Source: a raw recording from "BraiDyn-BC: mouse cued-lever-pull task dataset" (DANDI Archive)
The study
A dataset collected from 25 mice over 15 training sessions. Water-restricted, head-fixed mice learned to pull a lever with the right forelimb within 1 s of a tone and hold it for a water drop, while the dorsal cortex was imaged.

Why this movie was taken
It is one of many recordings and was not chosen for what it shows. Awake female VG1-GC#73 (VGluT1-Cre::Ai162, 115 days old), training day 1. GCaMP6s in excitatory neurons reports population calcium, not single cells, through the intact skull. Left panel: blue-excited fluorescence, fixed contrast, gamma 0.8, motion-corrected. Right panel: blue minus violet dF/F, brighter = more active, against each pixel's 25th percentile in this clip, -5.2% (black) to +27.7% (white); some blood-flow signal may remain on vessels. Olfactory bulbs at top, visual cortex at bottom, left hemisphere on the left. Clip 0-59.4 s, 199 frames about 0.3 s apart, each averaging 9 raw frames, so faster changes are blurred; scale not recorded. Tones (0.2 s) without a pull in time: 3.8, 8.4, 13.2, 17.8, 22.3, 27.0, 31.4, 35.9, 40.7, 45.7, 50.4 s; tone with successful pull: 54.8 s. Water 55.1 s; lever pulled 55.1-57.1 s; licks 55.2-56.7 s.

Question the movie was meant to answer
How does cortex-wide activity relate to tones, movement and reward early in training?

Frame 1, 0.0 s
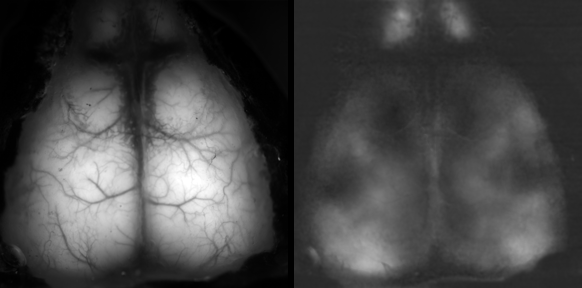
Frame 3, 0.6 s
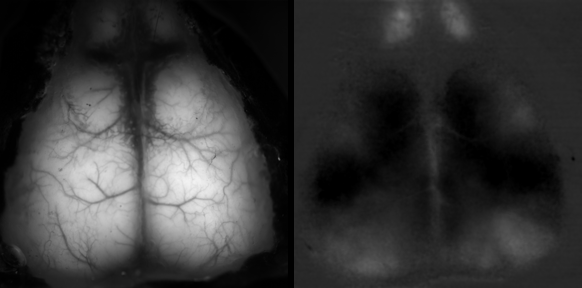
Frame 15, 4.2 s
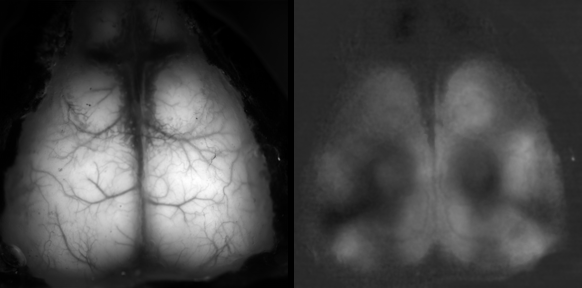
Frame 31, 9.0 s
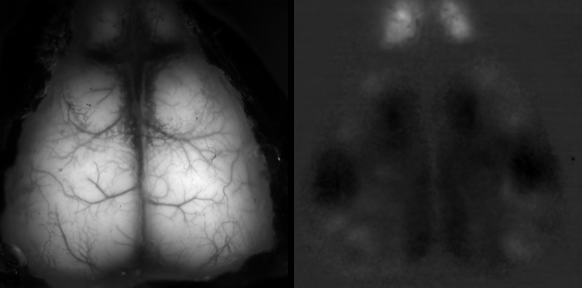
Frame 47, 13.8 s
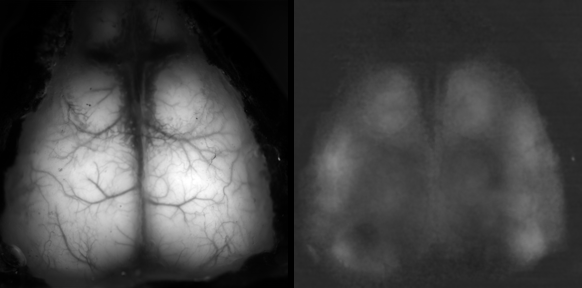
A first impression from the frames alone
Bulb signal opposes frontal cortex, then stays high after the rewarded pull. Frames: the bulbs are bright when frontal cortex is quiet (9.0, 23.7, 37.2 s) and dim or below baseline when it is active (4.8, 26.4, 33.6, 50.7, 53.4 s). From 55.8 to the end they stay bright while frontal cortex falls. A similar bright spell at 42.3-44.4 s had no reward, so movement alone may explain the late one. Inference: sniffing, neuromodulatory inhibition of the bulb, or a breathing-linked state could couple the two oppositely; the notes report that the bulbs lead slightly. Exceptions at 14.4 and 22.8 s show that the coupling is loose. A blood-volume effect over the bulb is not excluded.

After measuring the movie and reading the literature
Smell-centre glow opposes frontal cortex in one session
In one of six one-minute recordings, from a mostly still mouse, the olfactory bulbs brightened when inner frontal and barrel (whisker-touch) cortex dimmed; in the other five the two were unrelated or rose together, and the cause was not tested because breathing and pupil are not in the movie.

What could not be tested comes first: breathing, nose movement and pupil are not in these movies, so the cause of this pattern is inferred, and a separate bulb violet trace cannot be recovered.

In this movie the olfactory bulbs run opposite to medial frontal cortex. Zero-lag correlation is -0.53; the strongest, -0.62, has the bulb leading by 0.3 s; no circular shift matched either. Seven of seven 20-s windows show it, and coarser time bins do not change it. It survives removing tone-locked activity and the coarse load signal. The frames named by the first reader are right, exceptions included.

Frontal cortex is not special: barrel cortex opposes the bulb too (-0.39 to -0.42) and nearly duplicates the frontal signal. The late bright spell is not evidence about reward. Unrewarded peaks were as high, the largest movement of the clip coincides with it, and the clip stops before decay. After six other water drops the bulb rose clearly in five but stayed high in three.

The opposition is confined to 1 of 6 movies. The same mouse gives +0.43 at rest and +0.39 on day 14; three other mice give -0.10 to +0.15. None of 35 windows in these movies reaches the weakest main window.

My preferred account is a shared arousal or sniffing state, about 50%. The bulb rises with movement in 6 of 6 movies, and correlation is lower in quiet than active frames in 6 of 6, though significant alone in only 2. Published work adds that bulb traces match pupil dilation in this dataset, sniff bursts raise whole-bulb fluorescence and arousal hyperpolarises barrel cortex. Against it, removing movement frames lowers correlation anyway; quiet-frame opposition is not significant in any of the other five movies (pooled p 0.049); and in main itself the quiet/active difference is not significant (p 0.065). Medial frontal voltage rises with pupil in another study. So stillness alone does not produce it.

Could processing have made it? Averaging nine raw frames cannot create slow opposition, but makes the 0.3 s lead uninterpretable. The 25th-percentile baseline shifts levels, not correlations; damping shrinks bulb amplitude. Choosing one minute matters most: a whole session might differ. Projecting light through skull allows stray light, which would add positive coupling, and blood signal, which remains possible since blue-only r (-0.46) includes it.

The nearest paper is the dataset's own, PMC12307678. What is left as new is one clip-long opposition of unknown cause. Pupil and nose video for whole sessions in the dandiset would decide it.

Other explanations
1. Something peculiar to this one session or minute (engagement, drowsiness, odour, or a chance run), about 22%. For: 7 of 7 main windows against 0 of 35 others. Against pure chance: p < 0.01, and bulbs of other movies against main frontal give |r| <= 0.08.
2. Blood-volume residue, about 17%. For: dim bulbs, unit-gain violet subtraction, estimated frontal violet r -0.59 with corrected frontal and +0.34 with bulb; published negative frontal haemodynamics with pupil. Against: blue-only r is still -0.46, but blue also contains blood signal, so this excludes only the subtraction step. Bulb violet could not be recovered because dim pixels are damped.
3. Direct or neuromodulatory inhibition between bulb and frontal cortex, about 8%. For: 0.3 s bulb lead in main. Against: barrel shares it; in the same mouse on two other days the sign is positive, with peaks where frontal leads by 0.6-0.9 s. Untestable at 0.3 s averaging with GCaMP6s.
4. Movement, scaling or stray light, about 3%. Shifts 0.02 px. Stray cortical light gives positive coupling and may hide opposition elsewhere (dark band-bulb r up to 0.95). Regressing it turns all six negative, three significantly, but the band contains frontal light, so this step is biased.

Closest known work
Nearest: PMC12307678 (opened): same dataset; bulb tracks pupil after pulls and MOs recovers fast. Left as new: opposition across a whole clip, mostly without pulls, in 1 of 6 movies.
PMC3610170 (opened): whole-bulb mitral/tufted fluorescence rises with sniff bursts, even in clean air, respiration-aligned. No neocortex.
PMC5883328 (passages): running/arousal hyperpolarises barrel cortex, effects differ by area. No bulb.
PMC11209646 (passages): pupil positive with medial frontal voltage, negative with frontal haemodynamics; counts against a simple arousal drop and for caution over blood signal.
PMC8007577 (passages): respiration-LFP coherence strongest in quiet waking, rats; a rhythm, not slow opposition.
PMC7378796 (passages): sniff-locking of bulb neurons by state; no cortex.

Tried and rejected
Tone locking as cause: r stays -0.53; the bulb itself has weak tone modulation (p 0.038, uncorrected). Registration shift. Violet subtraction as sole cause. Coarse time bins: same result at 0.3-2.1 s. Reward specificity: unrewarded peaks as high; mixed after other drops. Frontal specificity: barrel shares it. A general rule of opposition in stillness: 0 of 5 other movies significant. Not used as evidence because biased or able to create negatives: global-signal regression, dark-band regression, hindlimb regression (negative in 6 of 6, significant in 5; after adding load 4 of 6 significant, two near zero).

